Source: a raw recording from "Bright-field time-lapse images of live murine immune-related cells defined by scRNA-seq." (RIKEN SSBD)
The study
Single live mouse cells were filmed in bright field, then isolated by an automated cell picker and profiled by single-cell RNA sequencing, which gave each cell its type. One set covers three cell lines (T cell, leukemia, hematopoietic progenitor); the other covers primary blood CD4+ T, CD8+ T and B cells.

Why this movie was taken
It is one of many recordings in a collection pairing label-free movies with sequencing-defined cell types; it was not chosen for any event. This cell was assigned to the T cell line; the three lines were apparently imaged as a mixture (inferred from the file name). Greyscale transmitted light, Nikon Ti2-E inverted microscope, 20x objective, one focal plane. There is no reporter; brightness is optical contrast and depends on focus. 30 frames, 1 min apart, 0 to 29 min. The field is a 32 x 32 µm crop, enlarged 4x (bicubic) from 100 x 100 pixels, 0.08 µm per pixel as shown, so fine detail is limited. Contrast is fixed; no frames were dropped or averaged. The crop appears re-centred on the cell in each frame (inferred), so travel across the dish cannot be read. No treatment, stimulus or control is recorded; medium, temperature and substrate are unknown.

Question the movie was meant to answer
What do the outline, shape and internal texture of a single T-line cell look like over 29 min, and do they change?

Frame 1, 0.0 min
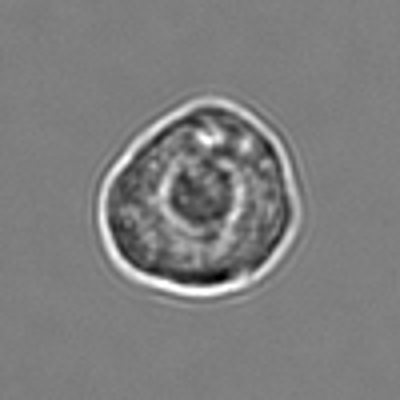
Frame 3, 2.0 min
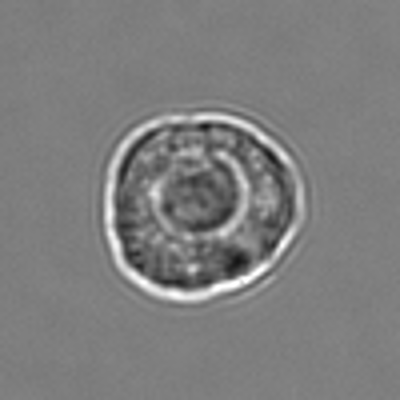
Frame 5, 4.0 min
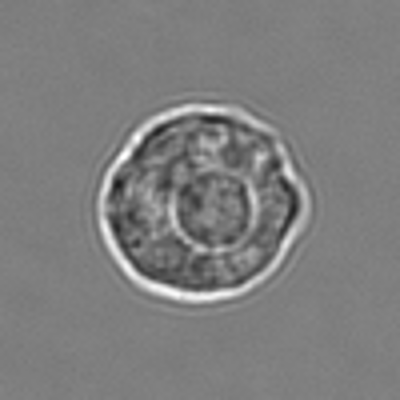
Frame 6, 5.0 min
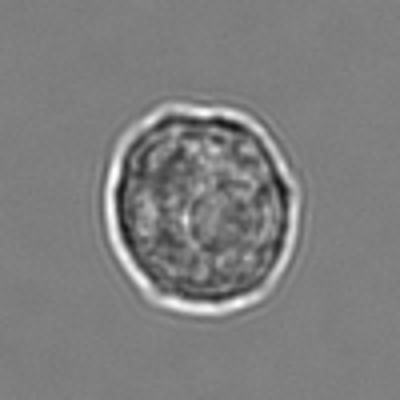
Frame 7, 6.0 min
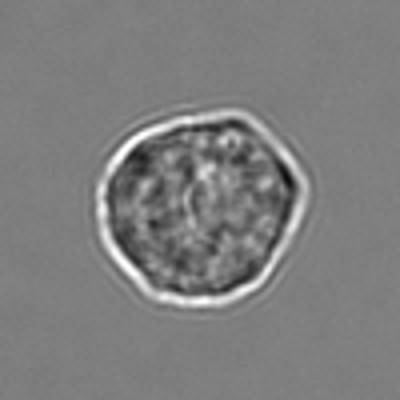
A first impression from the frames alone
A mottled, halo-edged body about 6 µm wide may not be the nucleus: vacuole, nuclear lobe or engulfed body. Seen: a sharply bordered round body, about 6 to 7 µm wide, recurs through the movie, moves off centre by 5 min and lies upper right at 23-29 min. From 23 min its dark mottled interior and pale rim resemble a small copy of the cell's own edge. Known: cycling lymphocytes usually have a nucleus that fills much of the cell, whereas this body as a sphere would fill only about 6%. Inference: it could be a nuclear lobe or a nucleus cut off its equator, a large endolysosomal or macropinocytic vacuole, or an engulfed or overlying apoptotic body or cell fragment. The last option is not in the notes and is plausible in a mixed culture, but nothing shows uptake. Smaller ringed bodies in other T-line cells of the collection suggest a recurring feature of the line.

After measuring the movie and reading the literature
A round ringed body inside a T-line cell
One mouse T-line cell shows a real, sharply outlined round body about 6 micrometres wide in 12 of 30 frames, at the start and end of the film, but an unlabelled single-plane film cannot tell whether it is part of the nucleus or something else.

The test that would settle this, a DNA dye with a z-stack, cannot be run here. What the body is therefore stays untested; that it is there does not.

In one T-line cell, 12 of 30 frames show a bright rim around a darker disc, 5.8-6.7 µm across the rim: at 0-4 min and at 23-29 min. The cell is about 14-15 µm wide. The body lies within 1.5 µm of the cell centre early, and 1.8-3.2 µm up and right late. The same 12 frames stand out when the fourfold enlargement is undone, so bicubic enlargement did not create it. No frames were averaged or dropped (record). The crop's re-centring could shift the whole cell but not the body within it. The single focal plane, however, could make a larger structure look like a small circle.

Several parts of the first account do not hold. The body is not followed throughout: 18 frames lack a full ring, and frames 10-14 and 18-20 have no convincing one on the right. That early and late rings are one object is inferred. Its interior is no more mottled than the rest of the cell (9 frames, p=0.73). Nor is a feature of the line supported: 0 of 5 other cells, three of the same line, reach the cut. That comparison is limited, because only 79 of 150 control frames match in focus and the margin over the best control is narrow (2.25 against 2.17).

Focus matters. The ring is strongest when the cell edge is weakest (rho -0.63, n=12), so the two probably lie at different heights.

The first reader rightly notes that 6 µm is small for a whole lymphocyte nucleus. A lobe, an off-centre section or a nuclear pocket remain possible, and by eye some frames show two compartments side by side. Published tomography finds nucleoplasm less dense than cytoplasm and nucleoli denser. The ring's contrast matches the cell edge, which leans towards a dense body, but the height difference weakens this. A nucleolus should sit in a larger nucleus, and no enclosing outline was found, though that search was never validated on a known nucleus.

I put a nuclear feature at about 45%, a dense or engulfed inclusion at 25%, a nucleolus at 12%, and the rest lower; these are judgements. No uptake is seen. The record does not mention the body, and no associated paper was found. Cell-in-cell structures are well known. What is left is one real body in one cell, without an identity.

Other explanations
1. Dense endolysosomal inclusion or engulfed apoptotic body, about 25%. For: sharp round outline, near-constant late diameter, rim like the cell edge; bright granules beside it. Against: no entry event; interior texture is no different from the rest of the cell; no label.
2. Large nucleolus, about 12%. For: nucleoli are denser than nucleoplasm and cytoplasm; dark disc nearer 5 µm; other T-line cells show about 3 µm dark ringed spots by eye. Against: very large; a search for an 8-12 µm bright outline enclosing the body found none in 12 of 12 clear frames (scores 0.67 or less). That search was not validated on a known nucleus. The reversed search reached 2.0-2.1 in frames 3 and 4 at 8-8.5 µm, which I read as the fall-off of the ring's own rim but cannot prove.
3. Body lying over or under the cell, about 10%. For: different focal height. Against: never seen to protrude past the outline in 30 frames, by eye.
4. Fluid-filled vacuole or macropinosome, about 6%. For: round, sharp. Against: contrast of the same sense as the whole cell, weakened by the height difference.
5. Noise or fitting artefact, about 2%. Against: 0 of 150 control frames above the cut; survives on the native grid.

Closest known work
Nearest opened: PMC7732746 (passages), optical tomography of HeLa and RPE cells: nucleoplasm less dense than cytoplasm, nucleoli denser. Same: label-free contrast of compartments. Different: cell type, 3D method with nuclear labels, no such body in a T cell.
PMC3674356 (passages): review of cell-in-cell structures. Same: a round body inside a cell. Different: the inner cell is identified, by nuclear stain or label in its Figure 1.
PMC6679011 (abstract only): label-free tomography of nucleoli in live cells.
PMC3824662 (abstract only): internalized immune killer cells in vacuoles inside tumour cells.
Left as new: only the description of one unidentified ringed body in one T-line cell; no new mechanism.

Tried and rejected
A wider search (down to 3.2 µm) locked onto a small dark spot in frame 3 and gave unstable centres in frames 6-14; the size-limited search replaced it. Letting circles approach the cell edge picked up the edge itself in several middle frames. Rigid frame averaging aligned poorly (correlations 0.32-0.66) and is used only as a picture. Side-restricted fits did not follow the body through frames 9-14. Texture as a mark of a distinct interior: no difference. An enclosing nuclear outline: none found.

